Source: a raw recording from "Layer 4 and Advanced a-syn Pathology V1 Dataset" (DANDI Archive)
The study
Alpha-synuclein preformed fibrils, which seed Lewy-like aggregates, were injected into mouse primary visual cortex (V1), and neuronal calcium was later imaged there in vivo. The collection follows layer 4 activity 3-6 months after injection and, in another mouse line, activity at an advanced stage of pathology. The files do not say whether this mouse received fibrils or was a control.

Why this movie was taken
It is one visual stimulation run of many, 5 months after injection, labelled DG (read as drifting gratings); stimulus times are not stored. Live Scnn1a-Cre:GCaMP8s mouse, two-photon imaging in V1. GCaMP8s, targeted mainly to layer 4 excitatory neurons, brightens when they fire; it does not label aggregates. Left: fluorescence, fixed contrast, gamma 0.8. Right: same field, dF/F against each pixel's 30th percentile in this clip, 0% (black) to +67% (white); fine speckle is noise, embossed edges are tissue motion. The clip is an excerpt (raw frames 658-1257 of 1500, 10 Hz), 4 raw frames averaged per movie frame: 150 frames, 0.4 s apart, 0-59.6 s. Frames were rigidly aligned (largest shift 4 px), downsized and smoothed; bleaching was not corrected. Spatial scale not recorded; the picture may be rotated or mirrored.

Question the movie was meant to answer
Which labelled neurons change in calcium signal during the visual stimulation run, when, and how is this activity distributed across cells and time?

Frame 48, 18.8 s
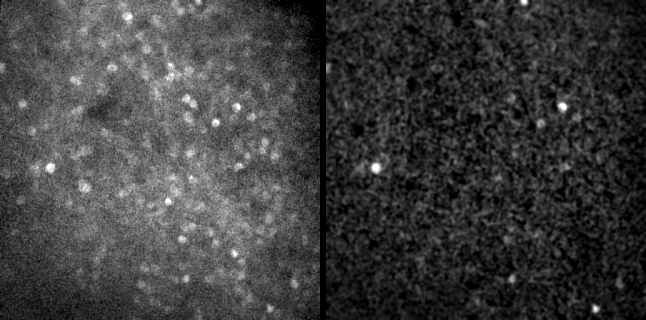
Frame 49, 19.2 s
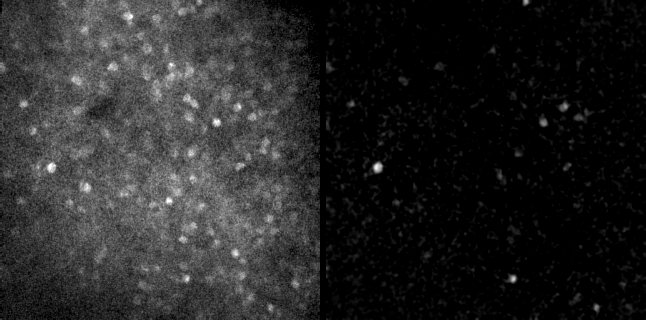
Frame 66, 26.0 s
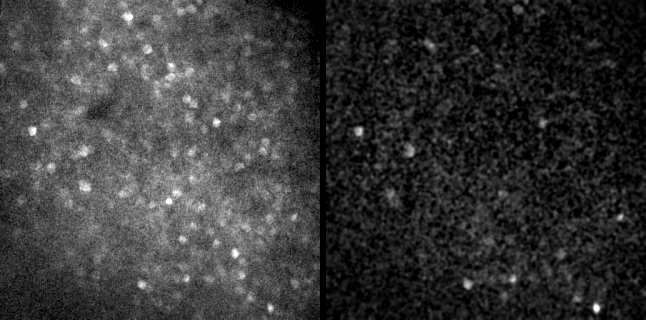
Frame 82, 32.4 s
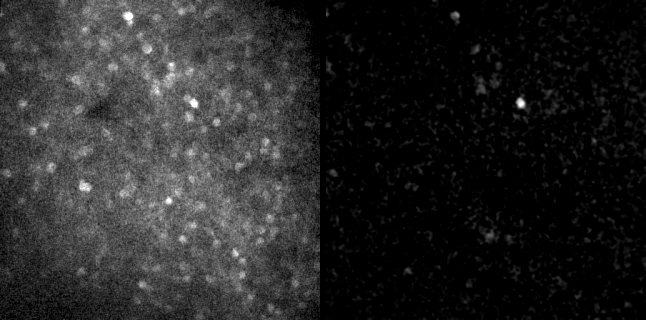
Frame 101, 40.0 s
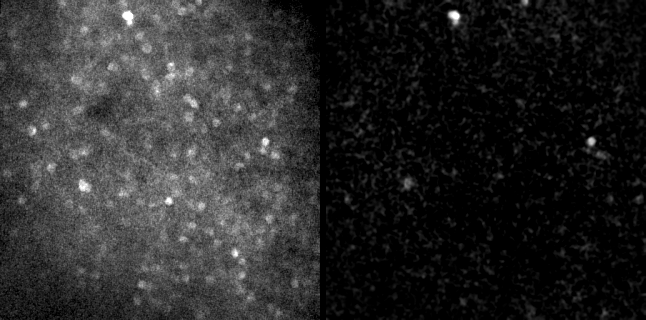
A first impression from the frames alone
Several neurons return about 32 s later, eight of the 4 s cycles. Seen: the upper soma is very bright at 18.8 s and again at 50.8 s, 32.0 s apart, and is near baseline or weak in most sampled frames between. Looser matches: the upper-middle cluster at 22.0 and 54.0 s, the soma beyond the gap at 20.4-25.2 and 52-57.2 s, and the lower-edge soma at 23.6-28.8 and 54.4-59.6 s. Inference: if gratings advance every 4 s, a repeating set of eight directions would bring tuned cells back after 32 s, so cells that seem to fire at random could be direction selective. Against it: the far-side soma is strong at 18.8-19.2 s but not obvious at 50.8 s, and the lower-corner and upper-edge neurons do not follow this interval. The clip holds fewer than two such periods, and the matches were picked by eye.

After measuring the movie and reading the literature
Some visual neurons fire again 32 seconds later
In one recording of mouse visual cortex, 26 of 71 measured cells tended to repeat their activity about 32 seconds (eight 4-second cycles) later, but the excess is not significant once other intervals are considered and it is missing from five other recordings, so a repeating sequence of stimulus directions is possible but not shown.

Two limits come first. The tests that would settle this, the stimulus log and all 1500 raw frames, are not available, and the test that allows for having chosen the interval came out against the claim (p=0.245).

The clip shows layer 4 neurons in mouse visual cortex during a run read as drifting gratings. The first reader saw cells fire again about 32 s later and proposed a repeating set of eight directions, one every 4 s.

The recurrence is visible. The upper soma brightens as a compact cell body at 18.8 s and 50.8 s, with 32 s its best interval (r=0.78), although weaker events occur between. Five of the seven cells matched to the reader's description return at 32 s; three have it as their best interval. Two upper-middle cells and the far-side cell do not follow it. Across the movie, 26 of 71 cells pass an uncorrected single-cell test at 32 s, against 7 to 17 at other multiples of 4 s.

Population patterns are also more alike at 32 s (+0.081) than at 28 s (-0.079) or 36 s (-0.049). Shuffling cycles made this look very strong, but flagged other intervals in other movies, including a spontaneous run, so it was discarded. Against surrogates keeping slow fluctuations and shared activity, p is about 0.03 for this interval alone. Without the named cells it is 0.065, without the best 20 cells the effect disappears, and it is absent at the phase of the largest average response.

Motion does not recur at 32 s. Field brightness does, weakly (r=0.29), but removing both leaves +0.071. Frame averaging gives ten frames per 4 s cycle and would not create the interval. Excerpting matters more: with under two periods, a chance match can look regular.

The 4 s rhythm is better founded: it appears here and in two of three other grating runs, and in neither spontaneous run. The 32 s return appears in none of five other movies, including a same-mouse grating run with clearer signals, where 9 of 162 cells pass. Injection shows that the measure responds to eight-step tuning but could miss a minority of tuned cells.

A fixed direction sequence and chance selection are therefore close, with chance slightly ahead. Recurrence is seen; its cause is untested. Direction-tuned layer 4 responses are already well measured (PMC7092962), and a comparable eight-direction experiment used random order (PMC6448874). The record names no stimulus order, and no source paper was found. Nothing here bears on alpha-synuclein.

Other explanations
(1) Fixed eight-direction sequence with direction-tuned cells, about 42%. For: 26 of 71 cells at 32 s, absent in 2 of 2 spontaneous runs; the upper soma has weaker events 16 s either side (2.8 s 0.21; 34.8 s 0.37). Against: 0 of 3 other DG runs, no population 16 s peak, corrected p=0.245, no excess at the main evoked phase. Injected eight-step responses raised the measure with the fraction of tuned cells (spontaneous 840: -0.030 to +0.010 at 20%, +0.049 at 40%; 837: -0.093 to -0.007 at 40%), so absence in 837 excludes strong tuning like that injected in many cells, but not in a minority. 
(2) Pseudo-random order with chance repeats of directions eight cycles apart: about 4%; inseparable without the log. 
(3) Processing or motion: about 2%. Averaging 4 raw frames makes 0.4 s frames, exactly ten per 4 s cycle, which does not create a 32 s return; the excerpt, however, limits the data to under two periods and could let a chance match look regular. Rigid alignment, motion and brightness do not explain it. 
Alpha-synuclein: untested, injection status unknown.

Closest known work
Nearest: PMC7092962 (opened, passages): drifting gratings in 16 (in one run 8) directions, mouse V1; around 90% of layer 4 cells respond and direction selectivity is measured. Same: direction-tuned layer 4 responses. Differs: known stimulus times, 6.5 s on and 13 s blank, no inferred period. 
PMC6448874 (opened, passages): 8 directions, five repeats, pseudo-randomised, V1. Same: eight-direction set. Differs: 3 s + 5 s trials, and a random order gives no fixed return. 
PMC6971207 (opened, passages): Scnn1a-Cre layer 4 calcium imaging with gratings; same cell type, different question (stimulus-specific plasticity). 
PMC8643497 (opened, passages for grating/direction/visual/trial): cortical activity in vivo in an alpha-synuclein seeding model; only reference-list hits. 
PMC11507930 (not opened; search results 15, 25): cortical inclusions imaged in vivo, about survival. 
Left as new: nothing biological; only an unproven guess about this file's stimulus order.

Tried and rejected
Permuting 4 s cycles gave p=0.0003 for lag 8, but the same test gave 0.0003 in 086 at 20 s and in spontaneous 197 at 28 s, so it is too lenient; replaced by covariance- and spectrum-matched surrogates. Raw lag correlations are inflated by drift. A max-contrast test gave p=0.317 and the standardised maximum 0.245. The cell bootstrap for lag 8 (0.044 to 0.141) is not proof, since cells are not independent. The on-minus-flank measure went against the claim at its best phase. Frame duplication, motion and brightness rejected as causes. Not runnable: stimulus log, all 1500 raw frames.

